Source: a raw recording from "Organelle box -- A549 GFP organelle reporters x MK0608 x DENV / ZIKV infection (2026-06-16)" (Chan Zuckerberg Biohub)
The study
Live human lung adenocarcinoma A549 cells carrying one GFP organelle marker and one mCherry virus reporter are filmed in 3D on a spinning-disk confocal, with or without dengue or Zika virus, and with MK-0608 (an inhibitor of viral genome replication) or its solvent DMSO.

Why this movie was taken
It is one of 9 fields from well A4, the uninfected, DMSO control for wells with Zika virus and/or 30 µM MK-0608; fields may overlap. Top left: GFP-SEC61B, marking endoplasmic reticulum (maximum projection, perhaps not the cells' whole depth). Top right: label-free phase, one plane. Bottom left: mCherry pAL17, a Zika translocation sensor; from general knowledge, such sensors are ER-anchored and enter the nucleus when cut by viral protease. Bottom right: merge, GFP green, mCherry magenta. Four frames, at 0, 6, 12 and 18 h after the first; cells can move, divide or detach unseen between them. 0.353 µm per pixel. Fluorescence is reduced in size, with gamma 0.7 and fixed contrast; bright parts can saturate. No bleaching, drift or focus correction.

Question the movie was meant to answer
Without virus or drug, how do the cells, their ER and the sensor's distribution look, and do they change over 18 h?

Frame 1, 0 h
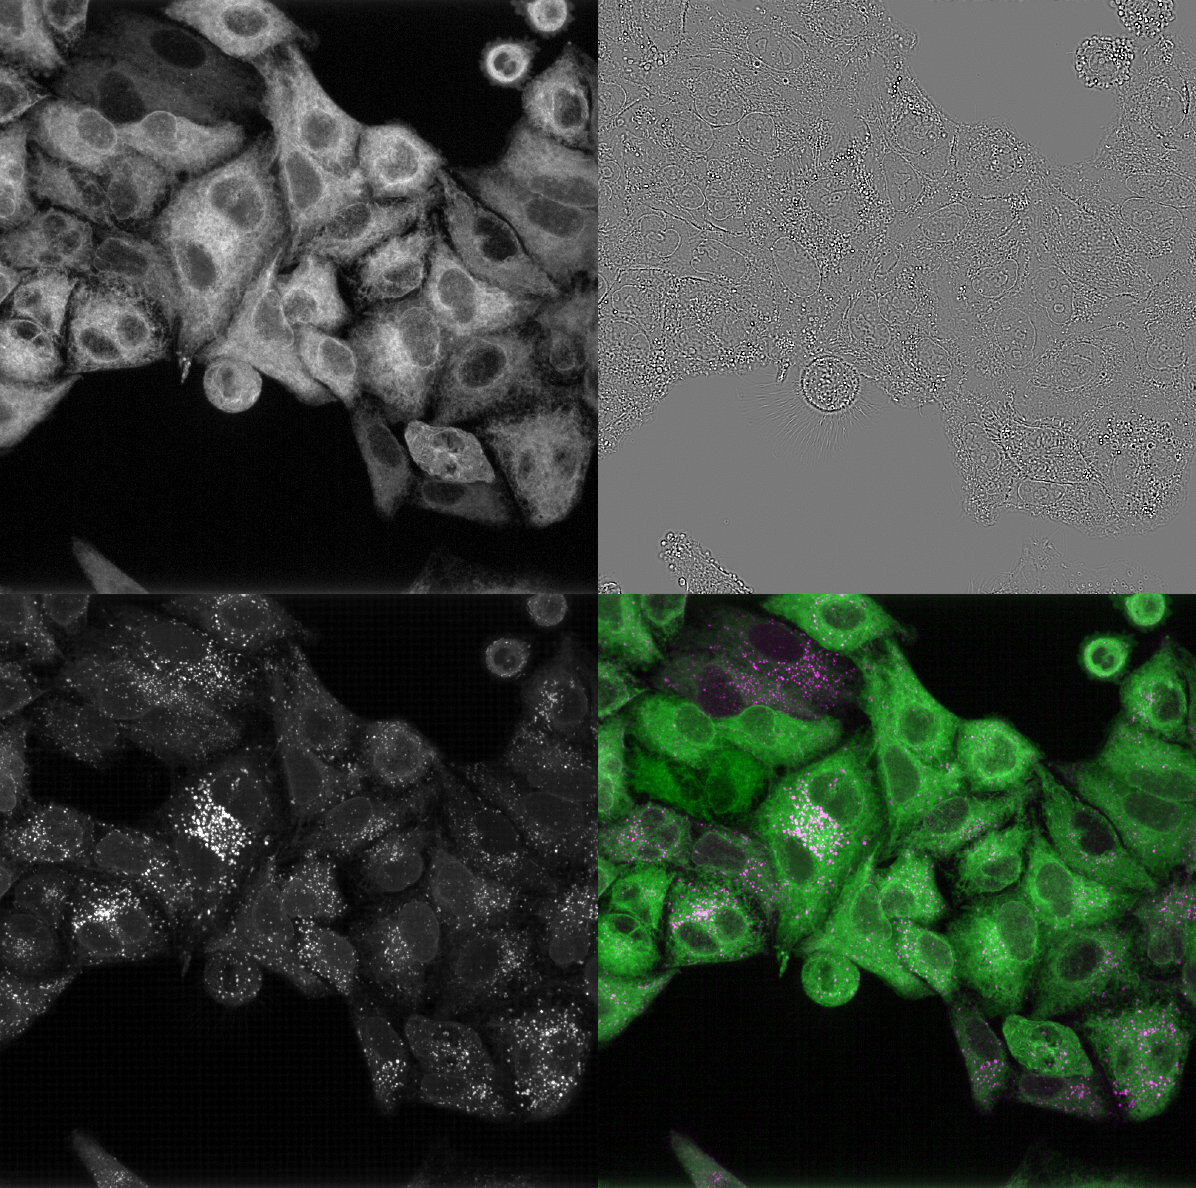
These A549 cells grow as a flat epithelial island, each with an ER continuous with its nuclear envelope. SEC61B, a subunit of the translocon that passes new proteins into the ER, traces that membrane as a dense perinuclear mesh thinning toward the margins, with rims around darker nuclei. The sensor is expected to stay anchored in the ER until Zika protease cuts it, sending mCherry into the nucleus; a related flavivirus reporter works this way (PMC9640912). With neither virus nor drug, this well tests how stable that uncut state and the cells themselves are.

The island looks mostly healthy and spread, with open gaps for growth. The sensor gives a faint haze, thin rims around many nuclei that fit ER anchoring, and many puncta, often clustered beside the nucleus. No nucleus stands out: typical nuclear haze is about 0.9 of that in the surrounding cytoplasm, and projection adds ER above and below. The puncta are not simple ER labelling; they are probably lysosomes or autophagic bodies, since mCherry keeps fluorescing in lysosomes (PMC3931630). Expression varies: two neighbouring cells on the left have SEC61B but no sensor above background, while a large, binucleate cell packs bright puncta between its nuclei. One rounded cell at the lower edge, tethered by radiating retraction fibres, is very probably in mitosis, because a band through its middle excludes both ER and sensor, as the spindle and chromosomes do in other cells (PMC9066052). Two granular round cells in the upper gap keep bright ER around a nucleus, so they may be poorly attached rather than dying.

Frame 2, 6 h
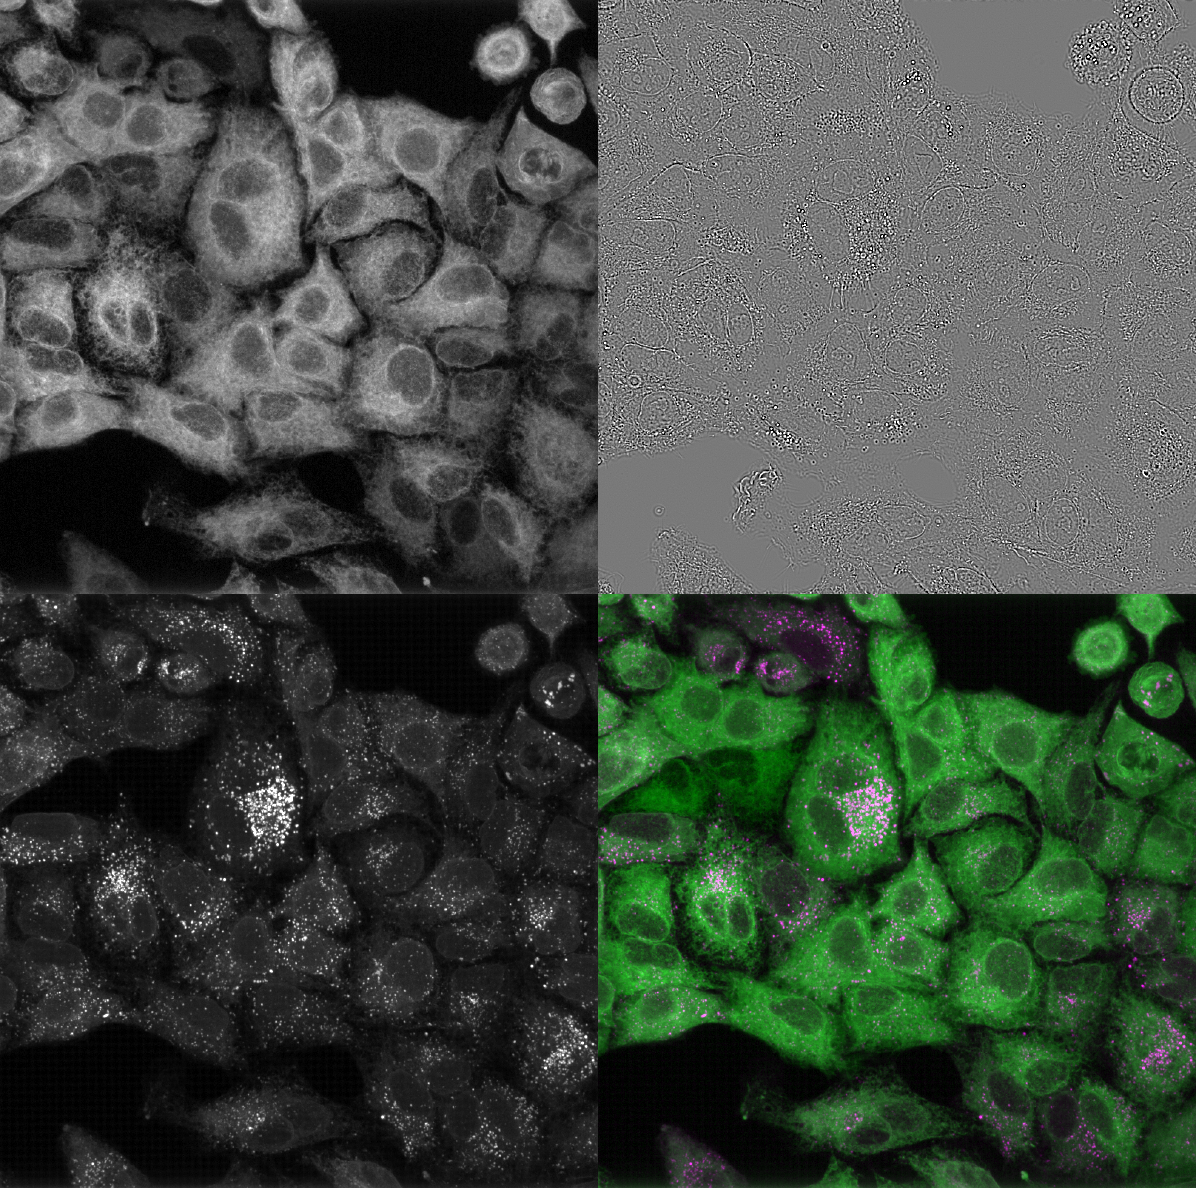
The uninfected cells kept growing and rearranging while the sensor stayed in its uncut pattern. No nucleus has gained an obvious mCherry signal. The rounded cell at the lower edge is gone and flat cells line that margin; two of them may be its daughters, though the division was missed. Near the top, two small, puncta-rich cells now sit side by side where one of two flat, SEC61B-poor cells lay. Their SEC61B is below most of the sheet but above that of the remaining flat cell, partly because they are compact: probably sisters that inherited low expression. Beside the upper gap, an angular cell that has not rounded shows irregular masses that exclude ER and sensor inside a ring of ER, probably condensed chromosomes early in mitosis. Next to it a newly rounded, smooth cell may also be entering mitosis.

Cells have spread into the lower gap, and covered area has risen from about 68% to 85% of the field. The sensor-poor pair is still sensor-poor, so that difference is stable. In the large binucleate cell the two nuclei have come together and the puncta that lay between them are gathered to one side; the nuclei may have displaced them, or lysosomes may be collecting near the centrosome. One granular round cell persists, while its neighbour has become angular and put out a process, so at least that one is probably alive and attaching.

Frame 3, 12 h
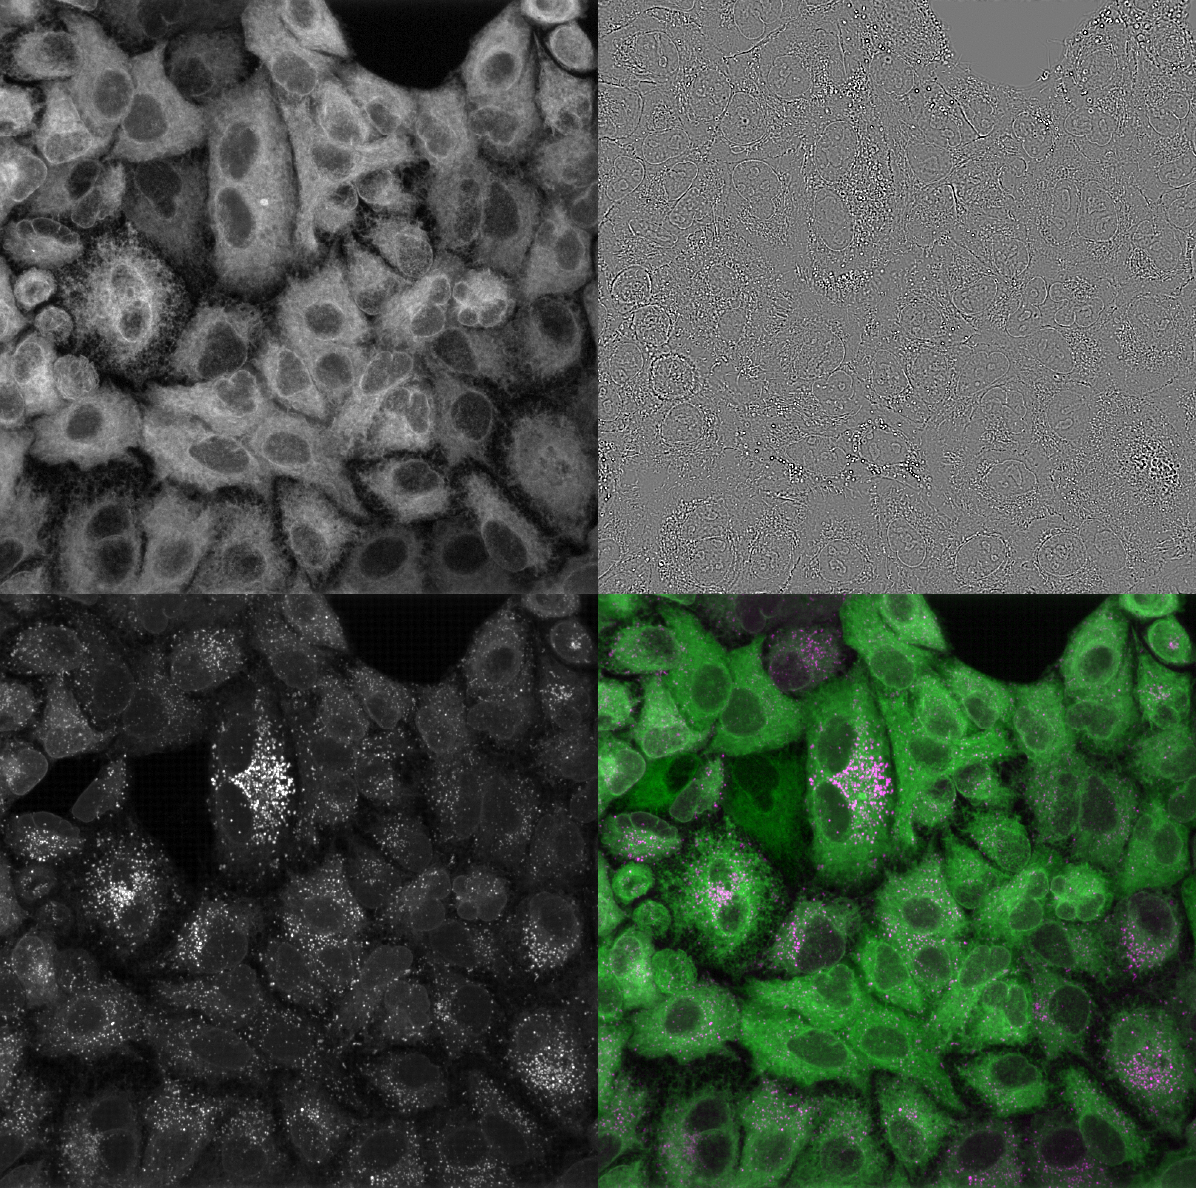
The uninfected cells have turned the island into a nearly continuous sheet, covering about 97% of the field. Spread cells now fill the lower gap, with lacy ER at their thin edges, and the upper gap has roughly halved. Migration could contribute, but proliferation probably does too: small compact neighbours are now common. Right of centre, several of them have deeply lobed nuclei with sharp rims of SEC61B and sensor. Phase shows nucleolus-like bodies within some lobes, so these look like interphase nuclei with finished envelopes rather than nuclei still reassembling after mitosis. Crowding could fold them, and one divided into several separate lobes might reflect an earlier faulty division. Of the small rounded cells at the left, an adjacent pair could be new daughters and a larger one could be in mitosis, although loss of adhesion is possible.

The sensor stays punctate and cytoplasmic. Faint haze over nuclei of compact, thicker cells is probably mostly projected cytoplasm, not cleavage. The large binucleate cell has elongated without dividing, its puncta still clustered beside its nuclei and matched there by coarse phase granules, which supports real vesicles. The sensor-poor cells remain so, even with an expressing cell now wedged between them. Where the granular round cell stood, a flat cell edged by similar coarse granules now borders the gap. That cell has probably spread, though its identity cannot be proved across six hours.

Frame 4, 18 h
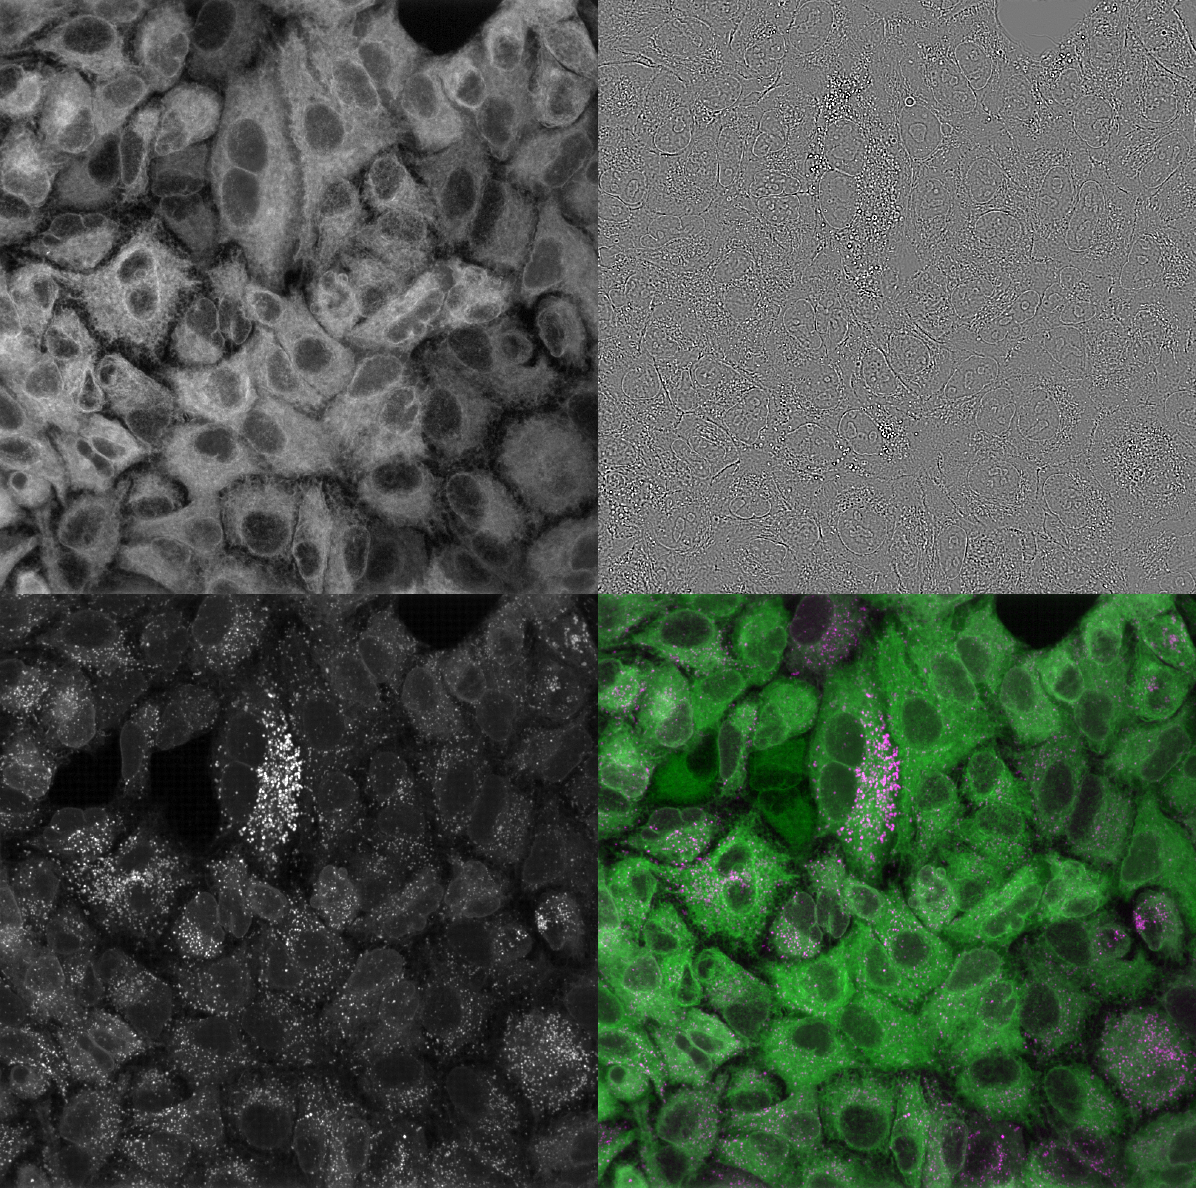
The uninfected cells continue to pack into a sheet that covers about 99% of the field, and division now has better support. By hand count, roughly 85 nuclei occupy a field that held about 45 at the start; since nuclei per covered area also rose, spreading alone cannot explain it, though cells also enter from outside. Between the sensor-poor cell on the left and the large binucleate cell, where one broad sensor-poor cell lay, two smaller ones now meet along a boundary. They are probably daughters, since both lack the sensor. Below them, a single puncta-rich cell has been replaced by two close nuclei with sharp SEC61B rims and most puncta beside one, perhaps another division with unequal sharing. The small rounded cells at the left have given way to compact, flat cells, which favours mitotic rounding, although some could have detached. Right of centre, nuclei are still lobed or beaded six hours on, which makes brief envelope reassembly unlikely.

In the binucleate cell, the puncta have spread into a band along one side of both nuclei. Coarse phase granules overlap that band only partly, and many also crowd one end where puncta are sparse, so not every granule stores mCherry.

No nucleus shows a clear sensor gain: nuclear haze is typically about 0.8 of the surrounding cytoplasm, whereas in a Zika-infected DMSO field filmed the same way most nuclei are several times brighter than their surroundings by this time. ER and nuclear rims remain intact. Over 18 h, crowding, shape and puncta position vary without virus, whereas the uncut pattern holds.

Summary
A549 cells keep a continuous ER, marked by SEC61B, that surrounds the nucleus and reaches the cell edges. The mCherry sensor should stay anchored there until viral protease cuts it, and it does faintly outline nuclei as SEC61B does. At 0 h the cells formed an island with open gaps, and one rounded cell with retraction fibres and an ER-free central band was very probably in mitosis. By 6 h cells were spreading into the lower gap, two small, SEC61B-poor cells near the top were probably new sisters, and a cell by the upper gap probably had condensed chromosomes. By 12 h the lower gap was filled, and several neighbouring cells had lobed nuclei. By 18 h only a small upper gap remained, and one sensor-poor cell had apparently become two. Covered area rose from about 68% to 99%, and hand-counted nuclei from roughly 45 to 85. Proliferation probably drove much of this, though cells also moved and no division was caught from start to finish. Throughout, interphase ER and nuclear rims stayed intact, while the sensor remained a faint haze with many puncta, probably lysosomal, whose clusters shifted position.

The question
Clearly answered for this field, within limits. Without virus or drug, the cells stay mostly healthy and pack together, as comparing 0 and 18 h shows best. Their ER stays a perinuclear mesh with lacy edges in spread cells, and individual layouts change with crowding and shape. Typical SEC61B brightness over the cells changes by less than about 10%, while sensor haze rises by about a quarter, possibly because crowded cells are thicker. The sensor does not move into nuclei: nuclear haze is about 0.9 of the surrounding cytoplasm at 0 h and 0.8 at 18 h, whereas the same measure in one Zika-infected DMSO field reaches about nine by 18 h. The limits are that projection hides weak nuclear signal, puncta outshine the haze, and six-hour gaps conceal divisions and deaths. This field alone cannot show what MK-0608 does, or whether DMSO itself matters.

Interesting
1. Two binucleate, puncta-rich cells, one large and central and one farther left, can be followed through all four frames without apparent division. They could be senescent or failed-cytokinesis cells storing undegraded mCherry. Their persistence is fairly sure; senescence is a guess. Test with LysoTracker or LAMP1, senescence-associated β-galactosidase and EdU.

2. Sensor-poor cells keep SEC61B, have no sensor above background for 18 h and seem to produce sensor-poor daughters. The reporter may be heritably silenced or missing. I am confident of the difference, moderately of inheritance. Such cells could be miscounted as uninfected. Test by sorting, regrowing, reporter genotyping and infecting them with an independent viral stain.

3. Lobed or clustered nuclei with sharp SEC61B rims are conspicuous right of centre at 12 and 18 h. Their persistence and nucleolus-like bodies argue against brief envelope reassembly, leaving crowding or faulty chromosome segregation. Another field of this well has such nuclei already at 0 h, so filming need not cause them. The shapes are clear, the cause is not. Test with a histone marker and a lamin stain, imaging every few minutes at several densities, with a low-light control.

